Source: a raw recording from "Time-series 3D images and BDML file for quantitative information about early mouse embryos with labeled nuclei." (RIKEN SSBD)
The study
Fifteen ICR mouse embryos with fluorescent histone H2B were imaged in 3D every 10 min for about 3.5 days from the pronuclear stage, to develop a method for segmenting nuclei. Eleven carry H2B-mRFP1; four, imaged under different conditions, carry H2B-mCherry.

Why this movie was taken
It is one of the four H2B-mCherry recordings, not chosen for any event. It shows one living embryo (Slc:ICR) in culture, with no treatment recorded, by confocal microscopy with a 20x oil lens. Grey is H2B-mCherry, marking chromatin (nuclei, mitotic chromosomes, polar-body chromatin); cell outlines are unlabelled. Single panel, 90 x 93 µm, 0.2 µm per pixel after 4x enlargement. There are 11 frames, 8 h 20 min apart, from 0 h to 83 h 20 min after imaging began (inferred from file numbers; time since fertilisation unknown). Whole divisions can fall between frames, and single nuclei cannot be reliably followed. Each frame is a lightly smoothed maximum projection of 51 planes 2 µm apart, so nuclei can overlap. Contrast is fixed (gamma 0.55, brightest spots clipped), without bleaching or drift correction.

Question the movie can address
How do the number, size, shape, brightness and arrangement of the labelled chromatin objects compare between time points?

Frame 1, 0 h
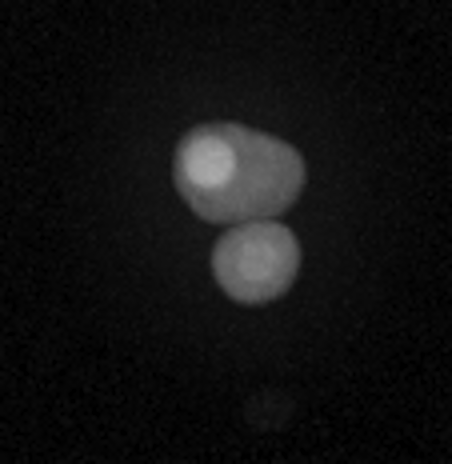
This is a mouse embryo before implantation, probably still a one-cell zygote in which the egg and sperm genomes sit in separate pronuclei. H2B-mCherry joins the nucleosomes, so it reports chromatin, while the cytoplasm and membranes stay dark. Normally the pronuclei replicate their DNA, move together and break down, and their chromosomes meet on the first mitotic spindle. Cleavage then divides the egg's cytoplasm without growth, and nuclei multiply and generally shrink on the way to compaction and the blastocyst. The unperturbed recording can test how chromatin objects change in number, size, form and arrangement over about 3.5 days, but sampling every 8 h 20 min will miss most mitoses.

Two large chromatin bodies touch in projection, one about 18 µm across and the other about 27 by 20 µm, as expected for late, closely placed pronuclei. Their smooth outlines and diffuse H2B, without condensed chromosomes, indicate interphase. The longer profile may include an overlapping object, and parental origin cannot be assigned. The compact, bright 10 µm body within it is most likely a large nucleolus precursor body holding tagged histone: the three other H2B-mCherry zygotes of this dataset show round bodies of 8–10 µm inside a pronucleus too, and mouse pronuclei fuse their small precursor bodies into one large one (PMC6101414). The fainter core in its partner may be another. The dim, separate spot is probably polar-body chromatin, perhaps degrading.

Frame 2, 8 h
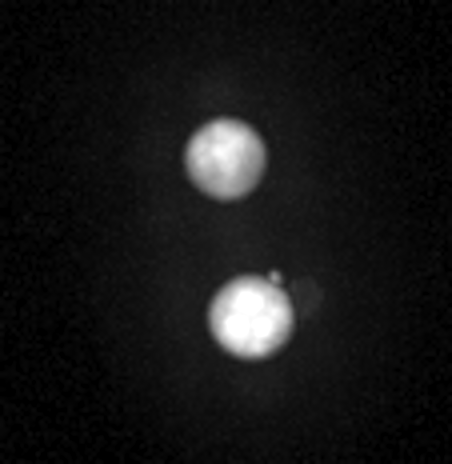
The embryo has most likely completed its first cleavage and now has two interphase blastomere nuclei, although the division itself fell between frames. The touching, unequal pronuclear profiles have given way to two round nuclei of nearly equal size, about 16 to 17 µm across, with centres about 32 µm apart. Presumably the pronuclear envelopes broke down, the parental chromosomes shared one spindle, and each daughter nucleus reassembled around a diploid set.

H2B-mCherry is much brighter, consistent with continued synthesis of the tagged histone and packing into smaller nuclei. It is also patchier, with three saturated domains in one nucleus that may be chromatin at nucleolus precursor bodies. The sisters' unequal brightness could reflect depth or real differences in H2B.

The 10 µm bright body is no longer distinct, as expected if it was a nucleolus precursor body that came apart at mitosis. A 3 µm body beside the brighter nucleus could be a micronucleus from a missegregated chromosome or a polar-body fragment; the faint neighbour is probably polar-body chromatin.

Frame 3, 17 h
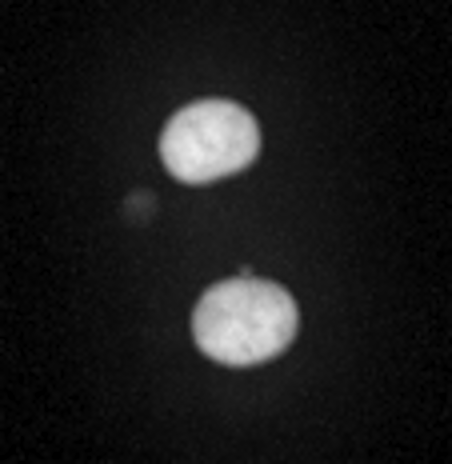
The embryo is still at the two-cell stage, and its interphase nuclei have grown. They now measure about 20 by 17 and 21 by 18 µm, up from round 16 to 17 µm profiles, and one is flattened on the side facing its sister. Nuclear import of proteins and chromatin decondensation probably drive this swelling. Two nuclei after another 8 h fit the mouse's long second cell cycle. In other mouse embryos, major activation of the embryo's own genome occurs during this cycle, but H2B cannot report transcription.

The brighter nucleus has lost its saturated domains, and both now show similar, finer-grained H2B, which suggests more dispersed chromatin. Only that nucleus has dimmed; its sister is slightly brighter despite being larger, and the summed signal is up by about a quarter, although clipping at 8 h exaggerates the rise. The embryo has therefore probably kept adding tagged histone while the dense domains spread out. The sisters' near-equal brightness argues against a lasting difference in H2B between them.

A small, dimmer body still abuts one nucleus, modestly favouring a micronucleus. The faint body now lies near the other nucleus; polar-body displacement, embryo rotation or a second polar body could explain this.

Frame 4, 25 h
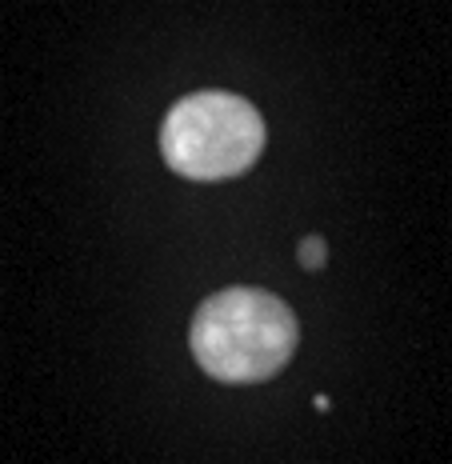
The embryo is still at the two-cell stage, with both blastomeres in interphase and probably late in their cycle. Two nuclei are present at 8, 17 and 25 h, so this stage has lasted at least 17 h, within the range known for the mouse's long second cycle, much of it G2. The nuclei have grown slightly, to about 21 by 19 and 22 by 20 µm, which fits continued protein import.

Their chromatin has reorganised: H2B now gathers into four or five broad patches in one nucleus and mainly one in its sister, against a dimmer background. Other late two-cell mouse embryos assemble pericentromeric DNA into chromocentres, a possible explanation. Early condensation is another, but no separate chromosomes are visible.

The small bright body now lies about 8 µm from the nearest nucleus. If it is the one that abutted that nucleus, the micronucleus reading weakens but survives, since micronuclei can move through cytoplasm. The larger dim body, now sharper and on the opposite side, remains probable polar-body chromatin; displacement, rotation or a different polar body could explain the change.

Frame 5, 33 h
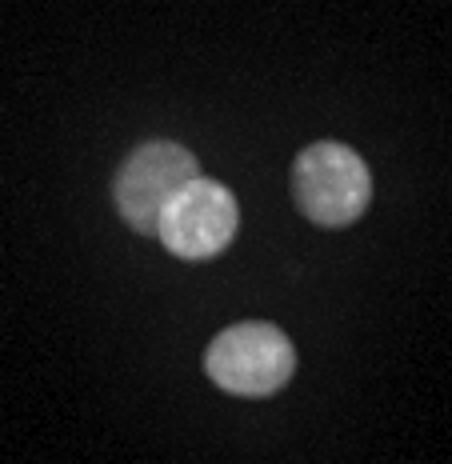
The embryo has reached the four-cell stage: both blastomeres have divided since 25 h, and four interphase nuclei replace two. Neither mitosis was captured, so their order is unknown, but both fell within about 8 h, ending the long second cycle. The nuclei are now about 16 to 19 µm across, down from 19 to 22 µm, as expected when each reassembles in a smaller cell with a smaller share of importable protein.

Two nuclei overlap in projection, so they probably lie at different depths, as in the roughly tetrahedral packing common in four-cell mouse embryos. Depth may also explain the dim, featureless look of one of them, though lower H2B is possible. Two others carry discrete bright foci, probably chromocentres, which favours that reading of the 25 h patches over early condensation.

Neither small body is clearly visible. A micronucleus could have rejoined a main nucleus after mitosis; polar-body chromatin could have degraded or be hidden behind a nucleus.

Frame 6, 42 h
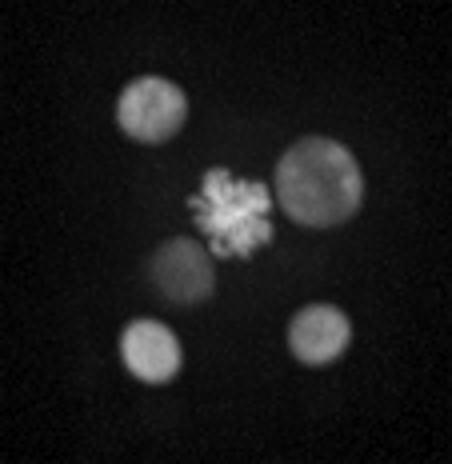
The embryo is partway through its third cleavage. Four small interphase nuclei, about 12 to 14 µm across, are probably the daughters of two blastomeres that divided since 33 h. A third blastomere is in mitosis, and the fourth probably keeps the single 18 µm nucleus, giving six cells. This staggering is common in mouse embryos, whose blastomeres run independent cell-cycle clocks. The divided cells completed their four-cell cycle in under 17 h, shorter than the two-cell stage.

The dividing cell has condensed its chromosomes into a rosette about 17 µm wide, with arms projecting outward. It is probably in prometaphase or metaphase, seen along the spindle axis. Mouse centromeres lie at chromosome ends, so spindle attachment can hold them inward while the arms splay out.

The undivided nucleus is within the size range of the four-cell nuclei at 33 h, so no swelling can be claimed for it, but it keeps bright foci, probably chromocentres, consistent with interphase before its own division. The daughters look smoother, perhaps because they have recently decondensed; the faintest is blurred and probably deep.

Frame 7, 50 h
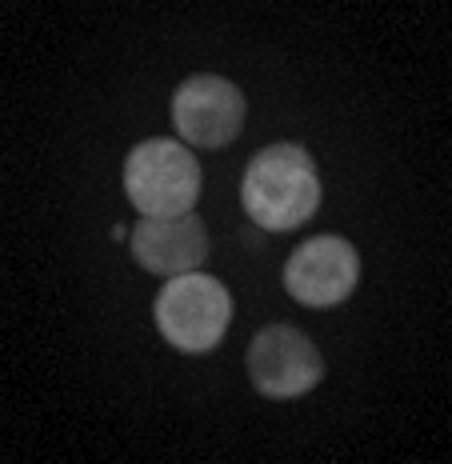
The embryo has probably reached the eight-cell stage. The chromosome rosette is gone and every visible nucleus is in interphase, so the dividing blastomere has presumably finished mitosis and its daughters have rebuilt their nuclei. Seven profiles are resolved. The largest, about 16 by 18 µm with a notched edge, may be two overlapping nuclei, making eight; otherwise it could be the undivided nucleus, leaving seven cells.

Most nuclei are now about 15 µm across, up from 12 to 14 µm in the newly divided cells at 42 h, as expected when interphase nuclei import protein and chromatin decondenses. Several have dim interiors bordered by brighter H2B, probably nucleoli with surrounding chromatin. Growth-related dilution may contribute to the lower brightness, as may bleaching or depth.

The nuclei surround a largely nucleus-free centre, but compaction cannot be judged without cell outlines. A 3 µm body outside the ring and a faint, blurred one within it could be polar-body remnants or micronuclei.

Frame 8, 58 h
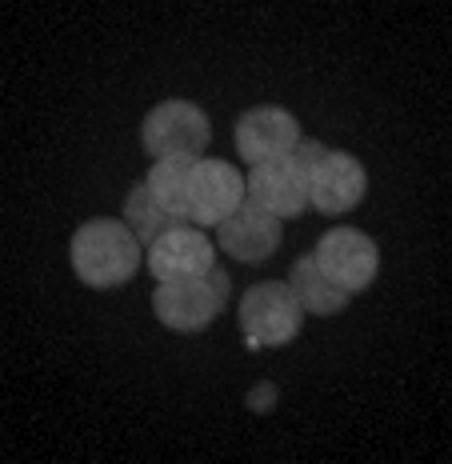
The embryo has completed its fourth cleavage round and is probably at the 16-cell stage, as about 16 interphase nuclear profiles replace the seven resolved at 50 h. Sixteen nuclei would favour the earlier reading of eight cells, with the notched profile being two overlapping nuclei. The divisions fell between frames, so their order is unknown.

Most nuclei have shrunk from about 15 to 12–14 µm, as expected when each daughter inherits less cytoplasm and importable protein. H2B-mCherry is dimmer, probably because replication spreads a limited tagged pool over more chromatin; bleaching and depth may contribute.

Nuclei now overlie the formerly open centre. In other mouse embryos, this round places some cells inside, the inner cell mass precursors, but a projection cannot separate inner nuclei from those above or below.

A dim 6 µm body outside the cluster is probably polar-body chromatin. The compact 3 µm spot at one nucleus's edge could be a micronucleus or condensed fragment; continuity with earlier small bodies is unproven.

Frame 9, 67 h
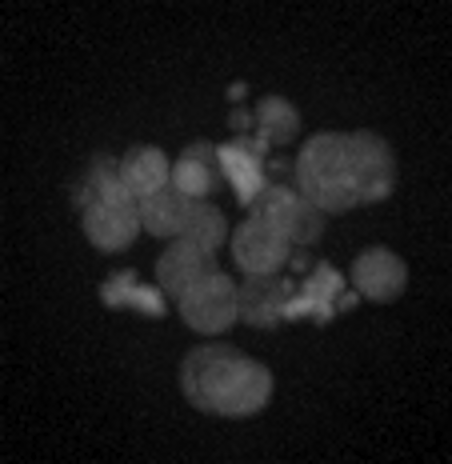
The embryo is apparently in its fifth cleavage round, with cells dividing out of step and possible signs of chromosome loss or cell death. About 18 to 20 interphase profiles are now discernible, up from about 16, though overlap makes this approximate. Many have shrunk from 12–14 to about 11 µm, as expected after another division.

Three bright, irregular chromatin masses lack smooth nuclear outlines, indicating condensation. The compact 12 µm wedge could be a tilted metaphase plate. The other two are more ragged, one with small pieces beside it. Another embryo of this dataset shows three similarly irregular but clearly chromosomal masses between its eight- and 16-cell stages, so mitosis is a good explanation here too; disordered mitosis or dying chromatin remains possible.

Several separate 3–5 µm bodies have also appeared. They could be micronuclei from missegregated chromosomes, which in mouse embryos become frequent at the morula stage (PMC10875028), or apoptotic fragments; the earlier polar-body remnant cannot be identified among them.

Two outer profiles are much larger, about 19 by 14 and 20 by 16 µm. Both look like overlapping nuclei: one has a notched, two-lobed outline, and the other a brighter oval lying over a dimmer one. This leaves little reason to invoke polyploidy. A blastocyst cavity cannot be judged without cell outlines.

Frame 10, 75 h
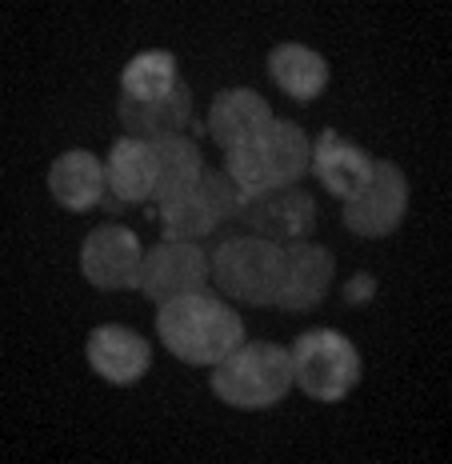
The embryo has left the burst of chromosome condensation seen at 67 h, and nearly all its cells now appear to be in interphase. The three bright, irregular masses are gone, and about 21 to 23 smooth profiles are discernible, slightly more than before, with overlap hiding others. This favours mitosis for at least some of those masses, although dying chromatin could have been broken down or engulfed. Fewer small bodies remain, including one about 6 µm across outside the cluster.

One outer nucleus has a smooth H2B rim around a dim core, probably a large nucleolus. A second, more ragged ring might instead be prometaphase chromosomes or marginated chromatin in a dying cell.

The nuclei spread over a wider area, about 70 µm, with several well separated at the edge. Some are oval, up to 17 by 13 µm, compatible with flattening trophectoderm. An early blastocyst is possible, but nuclei still overlie the centre, and neither cavity nor cell fate is visible. The dimmer central nuclei may be deeper or carry less H2B-mCherry.

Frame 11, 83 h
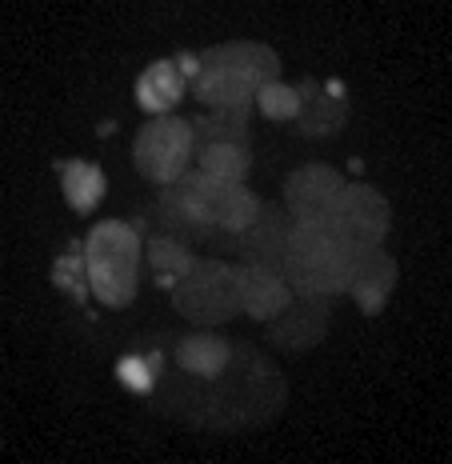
Several cells at the embryo's edge now appear to be dying, while the net increase in nuclei seems to have stalled. Three chromatin bodies there are abnormal: one condensed to about 7 by 5 µm, the brightest object; one angular mass of about 9 by 7 µm with a small projection; and, near that mass but some 25 µm from the brightest one, a ragged cluster of pieces. They resemble pyknosis and nuclear fragmentation. Apoptotic cells are common in other mouse morulae and blastocysts (PMC8085119), but mitotic failure, culture or imaging stress could contribute. A 10 µm nucleus divided into two bright bands could be in anaphase or have chromatin pushed aside by a nucleolus.

About 20 nuclear profiles remain discernible, so losses may offset divisions, although overlap hides some. Most are dimmer, consistent with H2B-mCherry dilution or bleaching.

One very faint oval, about 28 by 19 µm, meets the brightest condensed body and has a separate 10 µm chromatin body lying over it. It is more likely a whole cell with dispersed H2B than a giant nucleus: it is much fainter than the nuclei and has about the size expected for one cell at this stage, and in a mitotic zygote of this dataset unbound H2B lights the whole cytoplasm. A dying or dividing cell could look like this; an enlarged, perhaps polyploid nucleus is less likely.

The small bodies again number several, weakening the 75 h picture of a return to orderly interphase. No clear blastocyst cavity is evident, but a projection cannot exclude one.

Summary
A preimplantation embryo divides the egg's cytoplasm without growing, so each round gives more, generally smaller nuclei. H2B-mCherry shows this zygote, with two probable pronuclei and a likely large nucleolus precursor body at 0 h, becoming two-celled by 8 h. It kept two interphase nuclei through 25 h, which swelled from 16–17 to about 19–22 µm as chromatin spread and proteins were probably imported. Four nuclei were present at 33 h. At 42 h the blastomeres were out of step: four small nuclei, one larger undivided nucleus and one set of mitotic chromosomes. About eight cells were likely by 50 h and 16 by 58 h.

At 67 h, condensed chromatin masses and small fragments accompanied 18–20 interphase nuclei, suggesting mitosis with possible missegregation or death. Nuclei reached about 21–23 at 75 h and then stalled near 20 at 83 h, when three condensed or fragmented chromatin bodies at the embryo's edge suggested dying cells. No lineage, compaction or blastocyst cavity can be established from H2B alone.

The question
The movie answers it partly. Early counts are clear: two pronuclei (0 h), two nuclei (8–25 h), four (33 h), then five nuclei plus one mitotic figure (42 h). From 50 h, and especially 67–83 h, overlap makes counts estimates. Nuclei generally shrink with cleavage but swell within interphase (8 to 25 h); by 83 h sizes vary widely. Shape changes from smooth ovals to a chromosome rosette (42 h) and ragged masses (67, 83 h). Summed H2B signal at least doubles by 8 h, peaks at 17 h and then falls, with condensed bodies staying bright; projection, depth and bleaching prevent reading it as H2B amount. Nuclei spread from a pair into a crowded cluster about 70 µm wide, but projection hides inner versus outer position.

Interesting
1. A small chromatin body lies near a nucleus after first cleavage (8–25 h), and several appear at 67 and 83 h. Early chromosome missegregation is possible, but continuity is unproven and polar-body or apoptotic fragments compete. Confidence is low; the original 10-min 3D stacks, with lamin and centromere labels, could test it.

2. The two-cell sisters organise chromatin differently at 25 h: four or five H2B patches in one, mainly one in the other. They may be at different stages of chromocentre formation, which begins at the late two-cell stage (PMC7348780). The difference is clear in projection, but its cause is uncertain; pericentromeric FISH with a replication label, across many embryos, would test it.

3. A faint, roughly 28 by 19 µm H2B profile at 83 h touches the brightest condensed body. Its size and faintness fit a whole cell whose H2B has dispersed, during death or mitosis, better than a polyploid nucleus. Confidence is moderate for nearby death and for the whole-cell reading, low for polyploidy; 3D volumes, membrane and DNA-content labels, and caspase staining would separate these possibilities.

